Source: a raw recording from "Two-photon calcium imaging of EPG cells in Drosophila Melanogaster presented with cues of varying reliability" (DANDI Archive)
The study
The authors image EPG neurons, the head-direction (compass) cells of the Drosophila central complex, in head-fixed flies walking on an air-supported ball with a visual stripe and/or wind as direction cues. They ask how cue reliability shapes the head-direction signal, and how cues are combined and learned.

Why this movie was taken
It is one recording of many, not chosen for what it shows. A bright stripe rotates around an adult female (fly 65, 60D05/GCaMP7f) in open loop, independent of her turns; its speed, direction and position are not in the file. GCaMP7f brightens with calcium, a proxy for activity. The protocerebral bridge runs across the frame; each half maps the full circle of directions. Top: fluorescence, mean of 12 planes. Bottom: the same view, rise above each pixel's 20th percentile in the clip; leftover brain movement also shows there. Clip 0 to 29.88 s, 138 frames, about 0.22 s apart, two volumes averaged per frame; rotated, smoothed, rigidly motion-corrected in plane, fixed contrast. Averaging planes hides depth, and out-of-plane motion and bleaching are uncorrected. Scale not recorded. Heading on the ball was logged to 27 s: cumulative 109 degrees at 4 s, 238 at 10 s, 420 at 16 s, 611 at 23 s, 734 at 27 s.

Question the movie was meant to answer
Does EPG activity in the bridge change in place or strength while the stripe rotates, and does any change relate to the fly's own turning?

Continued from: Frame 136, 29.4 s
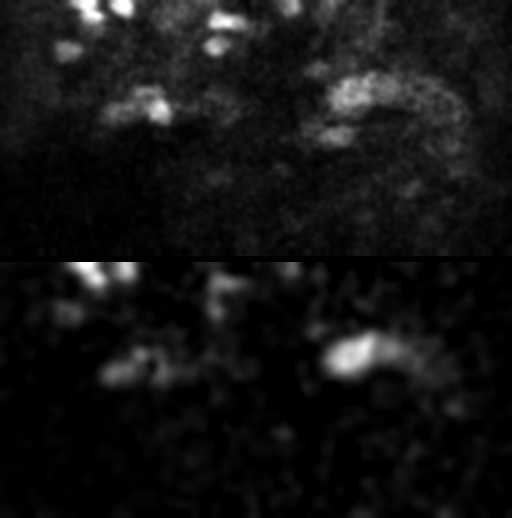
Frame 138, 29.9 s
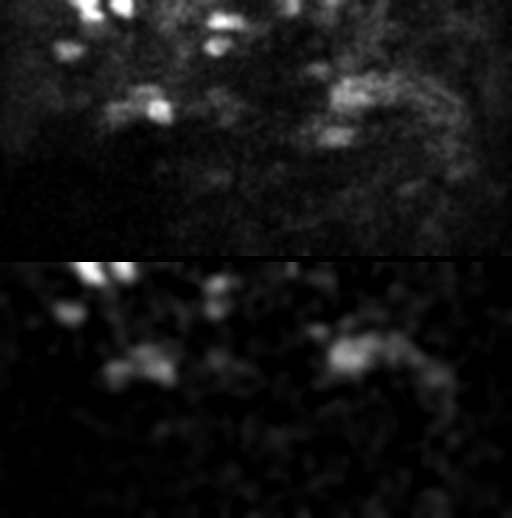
The EPG bump loses strength and flattens, so the sharpening in my last note was brief. In the strong half, the medial focus loses about a third of its rise by 29.9 s, most of it in the first step, while the lateral flank gains only slightly, so the bump is weaker and relatively broader rather than clearly moving. The peak stays medial. The other half shifts its weight from its lateral part to the bright standing spot nearer the midline, the direction that would match a slight lateral spread in its partner, though tissue movement could contribute at that spot. Inhibition may be loosening as visual and PEN inputs compete, and GCaMP7f decay could follow a fall in firing at this pace. The innermost glomerulus is still not recruited.

Across the clip, EPG activity changed in both position and strength. Several of the larger shifts toward or past the innermost glomerulus came during her fast turns, at 0 to 1, 9 to 10, 14 to 15 and 19 to 20 s, and the bump mostly held still while she did from 20.5 to 25 s. The returns the other way came without matching turns. Without stripe position, and with no heading logged here, a visual cause cannot be assigned or excluded.

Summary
EPG neurons carry the fly's sense of direction as a bump of activity, repeated in each half of the protocerebral bridge. From other work, recurrent excitation and Delta7 inhibition maintain the bump, PEN neurons shift it with turning, and ring neurons bring in visual cues. Here, the foci in the opening frame also open this fly's other recording, so they most likely belong to the start of the scan. By 1.3 s a bump formed in the medial arch of the strongly labelled half. Until about 18 s it mostly wavered between there and the innermost glomerulus (8.9 s shows it in the arch), with clearly matched copies at 16.1 to 17.2 s. It broadened laterally at 18.1 s and nearly collapsed by 19.2 s. It then wrapped across the end of the map, with the lateral glomeruli strongest and a matching rise in the other half at 20.1 s. It stayed lateral through 24.6 s, weakened at 26.4 s, and reached the medial arch by 28.4 s, where it remained, weaker, at 29.9 s.

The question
The movie answers the first part clearly: EPG activity changes in both position and strength. The rise is medial at 8.9 s, diffuse at 19.2 s, lateral at 24.6 s and medial again at 29.9 s, usually with parallel changes in the other half, though depth drift may affect strength.

It answers the second part only partly. The heading log, read each second, shows fast turns of 75 to 84 degrees at 0 to 1, 9 to 10, 14 to 15 and 19 to 20 s, and the bump shifted toward or past the innermost glomerulus in each. From 20.5 to 25 s she barely turned and the bump drifted by less than one glomerulus. From 1 to 27 s, turning and bump movement per second correlate moderately (r about 0.5 in size). The link leans on the wrap, falling to about 0.4 without it, and is weak in this fly's other recording (about 0.1). Shifts the other way, at 8 to 9 and 15 to 16 s, came without matching turns, so over the first 19 s the bump made little net progress while she turned 521 degrees. Turning probably contributes to some shifts but does not set the bump's position alone. Stripe position is missing, so its part stays open.

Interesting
1. The rotating stripe seems to have little hold on this fly's compass. In two other flies of the dataset shown a stripe rotating in open loop, one of them hardly turning, the bump cycled every 1.9 s; here no rhythm at that rate stands out from slower fluctuations. If the stripe moved alike, this fly's visual inputs may be weakly mapped onto her EPG cells, or outweighed by self-motion. Confidence is moderate that she differs, low on why. The stripe trace, and a closed-loop trial in the same fly, would test it.

2. Different probable cell bodies are raised at different bump positions: one group at 8.9, 19.2 and 29.9 s, another at 24.6 s. The second group follows the lateral glomeruli closely (r about 0.9), while tissue away from the bridge looks stable. Somatic calcium may reflect each cell's preferred direction. Confidence is moderate, because the link is looser in this fly's other recording (at most 0.5). Single-cell labelling and plane-by-plane analysis could link cell bodies to glomeruli.

3. The bump weakens before some relocations (19.2 s before the wrap, 26.4 s before the handover), and both came around fast turns. A weakened attractor may let turning input move the bump further than the turn itself. Confidence is low to moderate, because weakening at 24.6 s led only to a small shift. Aligning bump strength to turns and jumps across many trials, with PEN neurons silenced and a calcium-independent marker, would test this.

